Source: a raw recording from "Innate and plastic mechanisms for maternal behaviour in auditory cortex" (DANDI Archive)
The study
Isolated mouse pups emit ultrasonic distress calls, and virgin females can learn to retrieve them while co-housed with a mother and litter. The authors imaged calcium in excitatory or inhibitory neurons of the auditory cortex of female mice during tones, pup calls and tempo-morphed calls, to ask how much sensitivity to calls is innate and how experience and oxytocin shape it.

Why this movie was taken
It is one of many recordings, from different mice, stages and sounds, made to compare responses over co-housing. Mouse NV33 (C57BL/6), a virgin tested for retrieval every 12 hours, was imaged at first retrieval (noted as 5 days of co-housing). Pure tones in half-octave steps were played; their times are not stored. Two-photon imaging in vivo; one grey panel shows a calcium indicator (type not recorded) in inhibitory neurons, brighter as calcium rises with firing. About 0.26 s per frame; 58.62 s clip from raw frames 924-1157 of 1450, with its clock restarted at 0. A 5-frame (1.3 s) running mean and slight smoothing blur fast changes; fine flickering grain is photon noise. Fixed contrast; no motion or bleaching correction; scale unknown; the view may be rotated or mirrored.

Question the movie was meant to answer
Do inhibitory neurons change brightness while tones are played, and if so which cells, and when?

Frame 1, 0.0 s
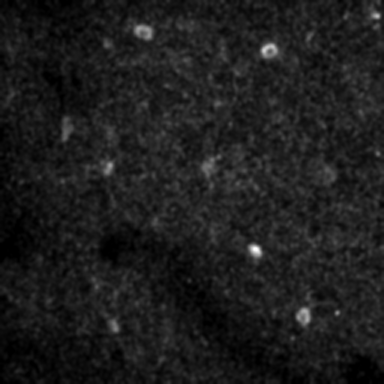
This is auditory cortex in an awake-or-anaesthetised (not stated) virgin female at first retrieval, with the calcium indicator confined to inhibitory neurons. Across cortex these are roughly a fifth of neurons, which fits the dozen or so scattered somata here; the unlabelled excitatory cells between them stay invisible. Sound reaches this circuit through thalamus and local excitatory cells. Interneurons that are driven fire, calcium enters through voltage-gated channels, and the indicator brightens for a second or more, while their GABA restrains neighbours and shapes tuning. The tones test which of these cells respond, and to what, once the female has begun retrieving pups.

At the start, three somata, two in the upper field and one low in the field, form rings around darker nuclei, as expected when indicator stays in the cytoplasm of healthy cells. The low one appears to send out a thin process. A compact cell between them is brightest and filled; it may be firing, but strong expression, indicator in the nucleus or a plane grazing the soma's edge would look the same. Fainter somata are probably out of focus, weakly labelled or quiet. The dim haze probably comes from neurites, and the dark oblique band probably marks a surface vessel's shadow. One frame sets baseline, not activity.

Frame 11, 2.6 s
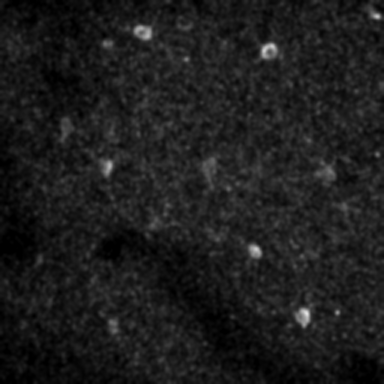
The compact interneuron probably begins the clip with raised calcium and then clears it as its firing slows. It stays bright to about 0.8 s, dims clearly by 1.3 s and then holds near that lower level. Pumps and exchangers removing calcium, plus the indicator's slow unbinding, could give a fall this quick, so strong expression alone no longer explains its early brightness. Two ringed cells go the other way: the upper left one gains about a third between 1.0 and 2.0 s, and the low one first dims slightly, then brightens from about 1.8 s. The upper right one barely changes.

A small shift in depth is a serious rival. Over the same period the dim multipolar cell to the compact cell's upper right gains sharper, process-like edges, a faint ring appears near the upper left ringed soma, and the low soma looks more filled. Fine structure emerging in several cells at once suggests that the plane moved, so I would not call these changes activity. With tone times missing, the compact cell's decline cannot be tied to a sound ending.

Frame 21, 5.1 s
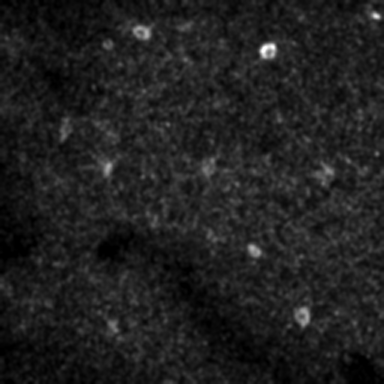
The inhibitory network's neuropil, its mesh of dendrites and axons, brightens across most of the field from about 3.3 s, peaks near 4.1 s at roughly twice its earlier level, and has faded by 5.1 s, most markedly right of centre. The vessel shadow stays dark, so the signal comes from tissue rather than stray light. Sound could drive such shared calcium entry into neurites. The rise and fall are smooth and, allowing for the running mean, last about a second, which a fast calcium indicator can follow, so brevity does not count against calcium.

The somata do not join in: the faint ones blur against the bright mesh and the low and compact cells dim. A brief movement through another depth could therefore contribute, although the ringed somata stay in place with little sideways shift.

The upper right ringed interneuron starts to brighten at about 2.8 s, before the mesh does, and by 5.1 s is clearly brighter than at 2.6 s, possibly a calcium rise. However, the low soma is again a ring and the central multipolar cell shows finer processes, so the plane may have settled slightly differently.

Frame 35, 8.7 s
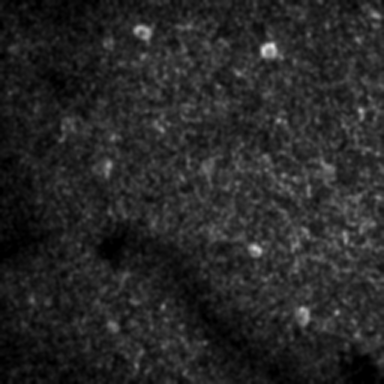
Several interneurons probably share a modest calcium rise. The compact soma brightens from about 5.6 s, peaks at 6.9 to 7.4 s and is back near its starting level by 8.2 s. The low ringed cell rises by about a third and falls over almost the same seconds, and so does the process-bearing cell above the vessel shadow, while the upper right ring holds nearly steady. Calcium entry during spiking followed by clearance would fit. Depth drift is not excluded, because a faint profile beside the vessel shadow emerges over the same period and the central multipolar cell becomes more compact.

By 8.7 s the neuropil brightens again, strongest right of centre, after these somata have dimmed. The somata again do not join, and the upper right ring dims. The interval of about 5 s matters: in other tone recordings of this dataset, from this mouse and two others, neuropil also brightens on a 5.1 s cycle at the same point of the recording, and in a pup-call recording from this mouse the spacing is 10.2 s or twice that. A sound-locked response, calcium in neurites or a movement the sound evokes, is therefore likelier than chance movement.

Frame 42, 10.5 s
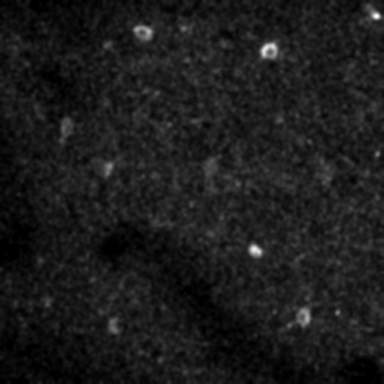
The second neuropil episode ends, and the interneuron somata stand out again. Neurite texture changes little until 9.5 s, thins by 9.7 s and is largely gone by 10.2 s. Over the same frames the upper right and low cells become clear rings again, the low cell's thin process reappears, and the central multipolar cell becomes a compact body. Calcium leaving the neurites would uncover the somata in this way. A plane returning to its earlier depth would too, and the genuine recovery of the upper right ring keeps that open.

Two interneurons are candidates for real calcium rises. A small profile in the upper right corner is already brighter at 9.7 s, while the neuropil is still fading, and peaks at 10.2 to 10.5 s. The compact cell brightens between 9.5 and 10.2 s, then holds. Both may be firing, perhaps to a tone or in association with a movement, but a return of the plane could also lift them, so this is weak evidence. Decay while neighbouring rings hold steady would favour calcium.

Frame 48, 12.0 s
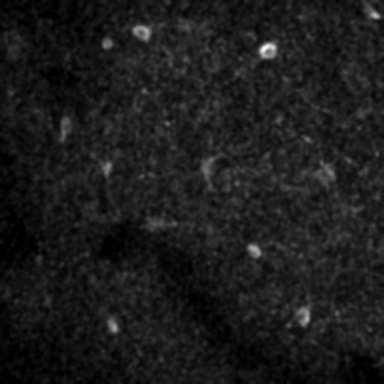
The imaged plane is probably sliding gradually through the tissue, so different parts of the same interneurons come into view. From about 11.0 s the central multipolar cell sharpens into a curved body with processes, and the right one gains structure by 11.8 to 12.0 s. A small round profile beside the upper left ringed cell and a neurite-like streak at the vessel shadow's edge also emerge, the small soma beyond the shadow begins to brighten, and the low ringed cell's thin process fades. Shared firing could brighten several cells, but would not reveal and hide fine structure this way.

Meanwhile the compact interneuron dims steadily from about 11.0 s, and the corner profile dips at 11.8 s. Calcium clearance is possible, and the upper ringed cells stay bright, but their altered outlines spoil them as steady references. The compact cell's first decline came with similar sharpening and a profile appearing near the same ringed cell, so that decline is also weak evidence of calcium clearance.

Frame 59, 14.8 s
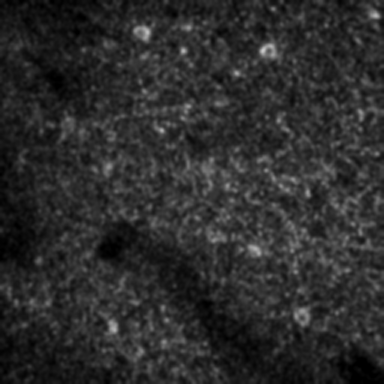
Several interneurons brighten together shortly before a third neuropil episode. The small soma beyond the vessel shadow more than doubles by 13.1 to 13.3 s, and the corner profile, the right multipolar cell and the cell above the shadow peak with it, while the profile beside the upper left ring peaks slightly earlier. They may share a drive, although neurites sharpen near the right multipolar cell at the same time, so depth may contribute.

The mesh then brightens between 13.3 and 13.8 s, peaks near 14.3 s and is fading by 14.8 s. Peaks now fall 5.1 s apart, so a regular driver such as the tones is likely. Calcium entering inhibitory dendrites and axons would light this mesh. Yet the upper right ring loses nearly half its brightness above background, the multipolar cells dissolve into the mesh, and the low cell becomes a complete ring as a long, thin neurite and new puncta appear. A small displacement, perhaps evoked by the sound, may therefore add to the response. Dark rounded gaps are probably unlabelled cell bodies or small vessels.

The compact interneuron fades before the episode and shows no clear new burst.

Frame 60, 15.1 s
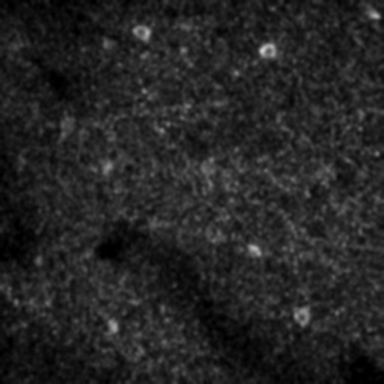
The third neuropil episode is ending. The mesh of inhibitory dendrites and axons keeps dimming between 14.8 and 15.1 s, most clearly right of centre, and the long neurite and the puncta below the upper ringed cells fade with it. This is part of a smooth fall lasting about a second rather than a single step. Because the running mean stretches fast changes, the underlying signal falls within roughly half a second, which suits either calcium leaving thin neurites, read by a fast indicator, or tissue settling back after a brief movement.

The somata recover as the mesh fades: the upper right ring brightens, the small round profile beside the upper left cell re-emerges, and the low ring looks partly filled again. The compact interneuron and the corner profile keep about the same brightness and stand out more against the darker surroundings. Neither shows a clear new calcium rise. Only their course over the next second or two, with stable outlines, could reveal one.

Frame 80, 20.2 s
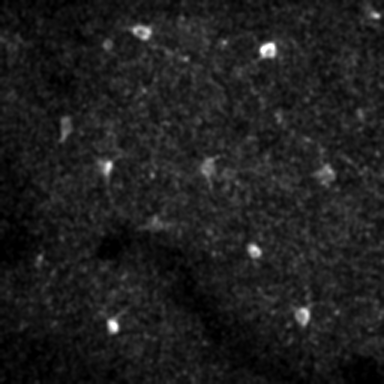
Several inhibitory neurons probably fire in the seconds after the third episode, at staggered times rather than as one network-wide burst. The strongest candidate is the right multipolar interneuron. It brightens mainly from 16.9 s, peaks near 18.4 s and falls by 19.5 s, while the multipolar cell near the centre stays visible and sharpens. A punctum to its upper left, perhaps on its dendrite, peaks with it. The bright, process-bearing cell above the vessel shadow peaks later, near 19.5 s, and the small soma on the shadow's far side dims until 17.4 s, then brightens strongly to about 20.0 s.

Calcium entry during spiking, followed by clearance, fits the staggered peaks, and differently tuned cells could follow different tones. Depth drift still contributes: processes and puncta sharpen by 19.5 s, and the two right-hand rings look more filled by 20.2 s, so the later rises are less certain. The compact cell shows only a late rise.

The neuropil brightens again near 19 s, only about a quarter as strongly as before but close to the time a 5.1 s cycle predicts, so the driver may be regular while its effect varies, as it would for tones of different frequency.

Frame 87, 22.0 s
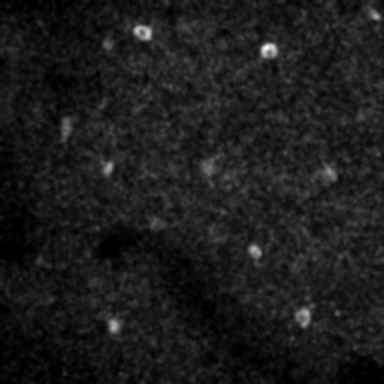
The imaged plane is probably sliding back through the tissue, so the interneurons lose fine structure and dim together. Between about 20.7 and 21.5 s, the neurites running toward the right multipolar cell and below the upper left ringed cell disappear, the processes of the multipolar cells fade, and both right-hand somata open into clearer rings around dark nuclei. The cell above the vessel shadow, the small soma on its far side and the compact interneuron all dim over the same period. Falling calcium could dim a soma and its dendrites, but it would not normally reshape several profiles at once. The upper left ring stays bright, so bleaching or a general loss of light is unlikely.

This reverses the structural changes that accompanied the late brightening before 20.2 s, so I gave those later rises too much weight as staggered firing. The right multipolar cell's earlier peak near 18.4 s remains a better candidate. No clear tone response stands out here, although modest calcium clearance could be hidden within the shared decline.

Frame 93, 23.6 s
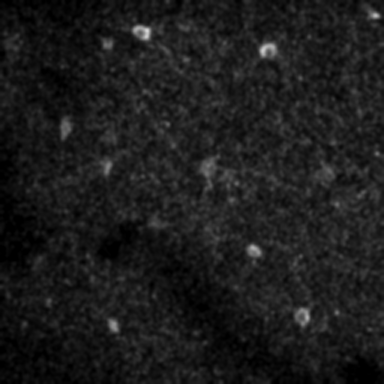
The imaged plane is probably drifting again, bringing some inhibitory neurites into view as parts of other cells leave it. By 23.0 s a thin neurite re-emerges below the upper left ringed interneuron, and the central multipolar cell shows a clearer descending process. Meanwhile the small soma beyond the vessel shadow narrows and dims, and the upper right ring thins on its lower side. The cells keep their places sideways, so any movement here is in depth.

The right multipolar interneuron is the best candidate for falling calcium. It dims progressively from about 22.3 s, losing its bright edge until only a faint, rounded body remains at 23.6 s, while the nearby central cell holds its brightness. Reduced firing followed by calcium clearance could produce this, but its changing outline makes loss from the plane at least as likely. No interneuron shows a clear new rise, so this interval offers no convincing tone response.

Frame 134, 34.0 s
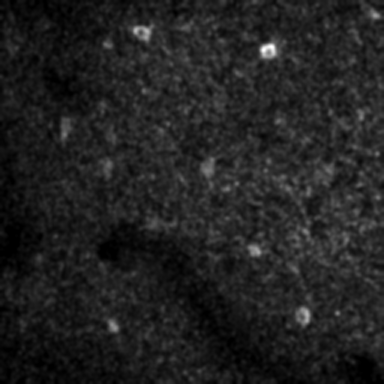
The compact interneuron probably fires its strongest burst so far. Its soma brightens from about 25.6 s, reaches the top of the display range at 26.4 to 27.4 s, about two and a half times its earlier brightness, and is back near baseline by 28.2 s. The field does not shift sideways, no neuropil episode accompanies it, and the low ringed cell holds steady. That makes firing in this one cell, followed by clearance of its calcium, likelier than movement. A smaller rise peaks near 31.5 s and falls by 32.8 s, when a larger outline leaves room for depth.

The upper right ringed interneuron follows, brightening mainly from about 32.8 s and staying bright at 34.0 s as the upper left ring thins. Its rise precedes the neuropil increase, making calcium plausible, but its squarer outline also suggests a shifted plane. The right multipolar cell, bright at 28.9 s, fades by 30.2 s with a nearby neurite, so loss from the plane remains likely.

The neuropil brightens faintly near 29.5 s, and by 34.0 s a strong episode begins right of centre, again without shared somatic brightening. Both fit the 5.1 s cycle, whereas the compact cell's peaks do not follow it.

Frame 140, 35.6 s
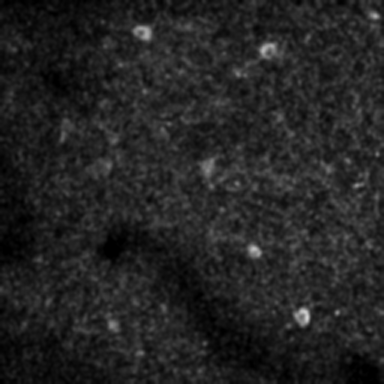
The neuropil episode ends much as the earlier ones did. The mesh of dendrites and axons brightens to a peak near 34.8 s, with a thin neurite and puncta near the compact interneuron, then fades between 35.1 and 35.8 s. The texture resembles that of the earlier episodes, so much the same neurites light up each time, either because one set of inputs drives calcium into them or because the tissue moves to much the same depth each time.

The tissue does not look exactly as before. The right multipolar cell and the small profile beside the upper left ring are faint, while puncta below the upper right ring and a short neurite farther right outlast the mesh, as slower clearance or a slightly different depth could leave them.

The upper right interneuron dims mostly by 34.8 s and stays dim. Calcium clearance is possible, but its filled square also opens into a ring, so its earlier rise is weak evidence of calcium. The compact cell and low ring end somewhat brighter; with the plane perhaps altered, neither is a convincing tone response.

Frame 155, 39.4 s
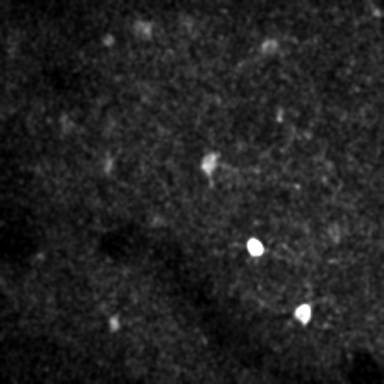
The compact interneuron and the low ringed one probably fire strongly and almost together. The compact soma dims until 37.4 s, brightens by 38.1 s, and reaches the top of the display range by 38.4 s. The low cell, after a small rise near 36.1 s, brightens sharply from about 38.1 s, and its ring fills. Faint processes near both cells also emerge, as calcium entering dendrites during spiking might produce. Both somata remain bright at 39.4 s, so clearance has not yet been seen.

The tissue moves as this happens: from about 37.9 s the whole field slides sideways, by 39 s about a quarter of a soma's width. The upper rings blur and dim, the right multipolar cell vanishes, and the cell above the vessel shadow peaks near 37.9 s and fades. The low soma came nowhere near this level earlier, so drift alone is unlikely, but the shared onset with movement keeps a depth artefact open. Movement, or the arousal that goes with it, could also excite both cells. The central multipolar cell nearly doubles too. Only a weak neuropil rise accompanies them, building by 39.4 s, after the somata, so no tone clearly starts the burst.

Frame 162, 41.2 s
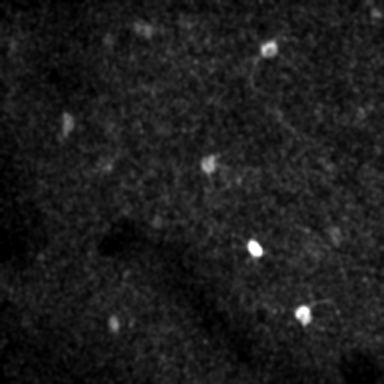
The compact and low ringed interneurons probably still hold high calcium, from continued firing or slow clearance after the burst. Both stay far brighter than their neighbours for the whole interval even as the plane moves, which strengthens the case that their shared rise was real. The saturated part of the compact soma narrows from about 40.4 s and the low soma regains its darker interior, so clearance may be starting, although a changed section would look similar and saturation hides the peak's course.

The drift shows in cells that trade places. An elongated soma left of the central multipolar cell emerges from 39.9 s, and the upper right ring sharpens and gains a descending neurite, while the upper left ring and its small neighbour fade and the central cell loses its processes. The low cell's curved process comes into view, but the faint neurites near the compact cell vanish while its soma stays bright, so I was too ready to link those to its calcium entry.

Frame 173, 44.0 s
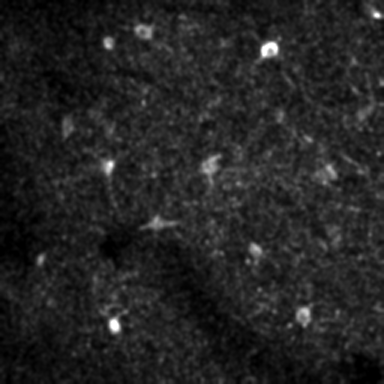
The compact and low ringed interneurons probably end their shared burst and clear its calcium. The compact soma dims from about 42.2 s. The low one first brightens again to a second peak at 42.2 to 42.5 s, then falls mainly by 43.5 s, opening into a ring. Its outline stays similar while the whole soma darkens, which favours pumping and buffering of calcium over loss from the plane, and its separate second peak suggests it is driven partly on its own. The compact soma's evidence is weaker, since it shrinks as puncta appear beneath it.

The tissue also slides back toward its earlier position. The upper left ring and its small neighbour, the left and right multipolar cells and a spindle-shaped cell beside the vessel shadow sharpen, while the elongated left soma fades. Because this return overlaps the pair's decline, drift may have exaggerated both their rise and fall.

The upper right ring and corner profile brighten early, by 41.7 s, and the small soma beyond the shadow follows. These cells may be firing, but the last gains forked processes, so depth is implicated there. No tone can be assigned.

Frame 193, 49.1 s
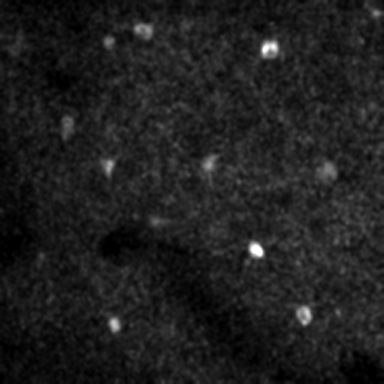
Most imaged interneurons brighten together early in this interval, then the compact one fires again. Near 45 s the upper right ring and its corner neighbour, the small profile beside the upper left ring, the multipolar and spindle-shaped cells and two somata beyond the vessel shadow all peak, several to the top of the display range, and the neuropil gains about a quarter. The compact and low ringed cells stay low. Shared input or arousal could recruit so many cells, but processes and forked neurites sharpen with them, so a change of depth probably contributes. The spindle cell and most processes fade by 46.6 s, while the soma beyond the shadow and the upper right ring decline over several seconds.

The compact soma brightens modestly by 46.6 to 47.4 s, slips back by 48.4 s, then rises steeply to the top of the display range by 49.1 s. The low ringed cell brightens more weakly, so the pair may share a drive, as near 39 s. Again the whole field begins to slide sideways, from about 48.6 s, just as the rise begins, so movement-linked firing or a depth artefact remains possible. A faint haze right of centre at 49.1 s may begin another neuropil episode.

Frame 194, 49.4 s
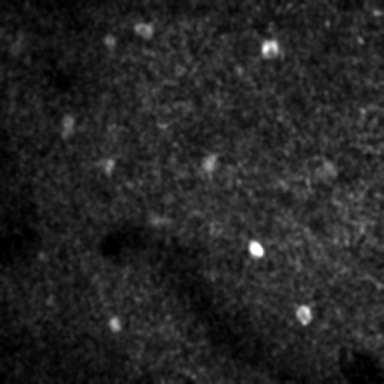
Another neuropil episode begins while the compact interneuron is still holding high calcium. The mesh of inhibitory dendrites and axons brightens, mainly right of centre, and short neurites appear beside the right multipolar cell and farther right, below the level of the compact soma. Meanwhile the right and left multipolar cells, the upper left ring and its small neighbour dim or blur. The tissue is also sliding sideways, so here movement certainly contributes, whether or not calcium also enters the neurites. The haze at 49.1 s was probably this episode starting.

The compact cell's saturated core widens slightly and the low ring stays bright. The compact soma rose before the mesh did, so the mesh cannot supply its signal, but its rise began with the sideways slide, so movement remains a possible cause of the burst or of its apparent size. Saturation hides whether calcium is still climbing.

This onset falls about 15 s, or three 5.1 s cycles, after the one near 34 s, and weaker brightenings near 40 and 45 s fall close to the cycles between. A regular driver such as the tones, or movement they evoke, would set that timing.

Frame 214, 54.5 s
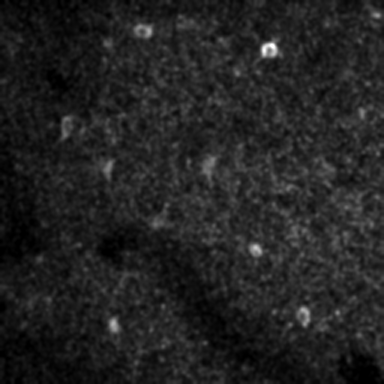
The compact and low ringed interneurons probably complete a second shared burst and clear its calcium. The low cell follows the compact one, filling and brightening to a peak near 51.2 s. It reopens into a ring by 52.7 s, while the compact soma stays saturated through 52.0 s, then falls steeply by 53.5 s. Both stay bright after the neuropil mesh, strongest near 50.2 s, has gone by 51.2 s, so the mesh cannot explain their signal. The upper right ring brightens as they dim, which argues against a general loss of light.

Movement remains a confound. The sideways slide is greatest near 50.2 s, still large at 51.2 s and mostly undone by 52 s, just before the pair dims. As the pair declines, the spindle-shaped cell beside the vessel shadow and the multipolar cells sharpen, and puncta appear beside the low cell, much as they did during the pair's first decline. Shared input, or movement that also excites both cells, could explain the repeat about 10.5 s after the first burst.

By 54.5 s the neuropil brightens right of centre again, on the same 5.1 s cycle, now with little sideways movement. That supports a regular driver, most likely the sound schedule, and shows that the mesh does not need a slide to brighten.

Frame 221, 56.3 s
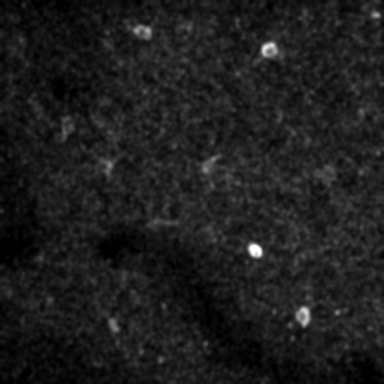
The compact interneuron probably fires another strong burst. Its soma changes little until 55.0 s, brightens at 55.3 s and reaches the top of the display range by 55.8 s, where it stays. The low ringed cell follows more weakly, brightest at 56.1 to 56.3 s, keeping its ring and neighbouring puncta, which favours calcium entry over a new section. Both hold or gain signal as the neuropil mesh, strongest near 55.0 to 55.3 s, fades by 56.1 s, so that episode cannot supply their brightness.

This time the field makes no large sideways slide, and the compact cell rises after the mesh, whereas near 49 s it rose first and with movement. Its firing therefore keeps no fixed delay from the neuropil cycle, and need not accompany a slide. The burst begins only about 6 to 7 s after the previous one, so the 10 s repeat I noted is not a fixed cycle.

The plane may still shift in depth: the central multipolar cell regains an oblique process and the spindle-shaped cell becomes a thin streak. The dimming soma beyond the vessel shadow is therefore ambiguous.

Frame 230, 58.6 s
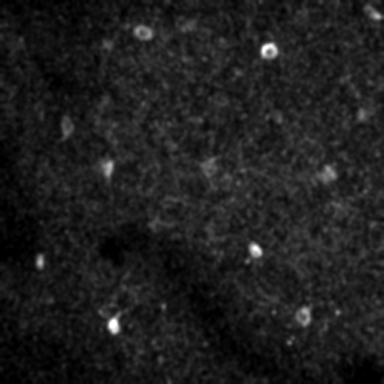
The imaged plane probably slides again, and depth may explain part of the compact interneuron's signal. Its soma dims sharply by 56.8 s and reaches its low at about 57.6 s, as the spindle-shaped cell, the right multipolar cell and curled neurites beside the low ring emerge. It partly recovers by 58.6 s as the spindle and curled neurites fade. The fall takes about a second, which a fast indicator could follow but a slow one could not, so its speed does not settle the cause. The last three strong declines all came with the spindle cell's return, so depth may have shaped the size of those bursts.

The soma beyond the vessel shadow brightens mainly from 57.1 to 57.6 s and stays saturated after the spindle fades. Firing is plausible, but its forked processes and another small soma emerging nearby implicate depth, as at 44 s. The upper right ring also brightens slightly.

The clip ends with some candidate active interneurons, but without tone times or motion correction no single cell is shown to respond to sound.

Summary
Inhibitory neurons in auditory cortex receive thalamic and local excitation. When they fire, calcium enters and the indicator brightens, while the GABA they release restrains neighbouring cells. Here about a dozen scattered somata stayed identifiable for 58.6 s, several with dark nuclei, as in healthy cells. The field slid sideways by up to about a quarter of a soma's width near 38–42 s and 48.6–52 s, and depth drift is likely elsewhere.

The compact interneuron peaked near 7, 27, 31.5, 38–42, 49–52 and 56 s. The low ringed cell joined it weakly near 7 and 56 s and strongly near 38–43 and 50–52 s. Most other somata brightened together near 45 s, and several near 20 s. The soma beyond the vessel shadow brightened near 13, 20, 42–48 and 57–58.6 s. The neuropil brightened strongly near 4, 9, 14, 35, 50 and 55 s and weakly near 19, 29.5, 40 and 45 s.

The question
The movie answers partly. Some inhibitory neurons do change brightness. The cleanest burst is the compact cell's at 26.4–27.4 s, when the field was still and the low ring steady. The compact and low cells' shared rises at 38–43 and 49–52 s are larger but began with the slides. The 45 s event came with sharpening processes, so depth may contribute.

The neuropil, not the somata, keeps the time expected of sound. Its strong brightenings fall every 5.1 s, each about a second long. Other tone recordings, from this mouse and two others, share this cycle at the same point of the recording, whereas this mouse's pup-call recording shows longer brightenings 10.2 s apart or twice that. The stimulus schedule is therefore the likely driver. No soma followed the cycle consistently, so which cells respond to which tones is not answered. Absence of an obvious response does not show the cells were unresponsive.

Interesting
1. The sound-locked neuropil signal may be calcium in inhibitory dendrites and axons, or movement evoked by tones; pure tones can elicit whisking with small body twitches in mice (PMC13326863). In one of the other mice, dendrites and somata brighten with the mesh, which favours calcium. Here some somata dim, so a small displacement may add. I am confident of the timing, moderately confident of calcium. Stimulus logs, face video and a calcium-independent marker would separate these.

2. The compact and low ringed cells repeatedly rose together. They may share input or electrical coupling, known between interneurons in layer 5 of somatosensory cortex (PMC5511827). Confidence is low to moderate, since shared movement could mimic it and the compact cell rose alone near 27 s. Volumetric imaging, then paired recording with cell typing, would test it.

3. Most other somata peaked near 45 s while that pair was low. Opposite depth profiles are likely; a brain-state change or inhibition between the groups is possible. Motion-corrected traces and silencing one group would test it.

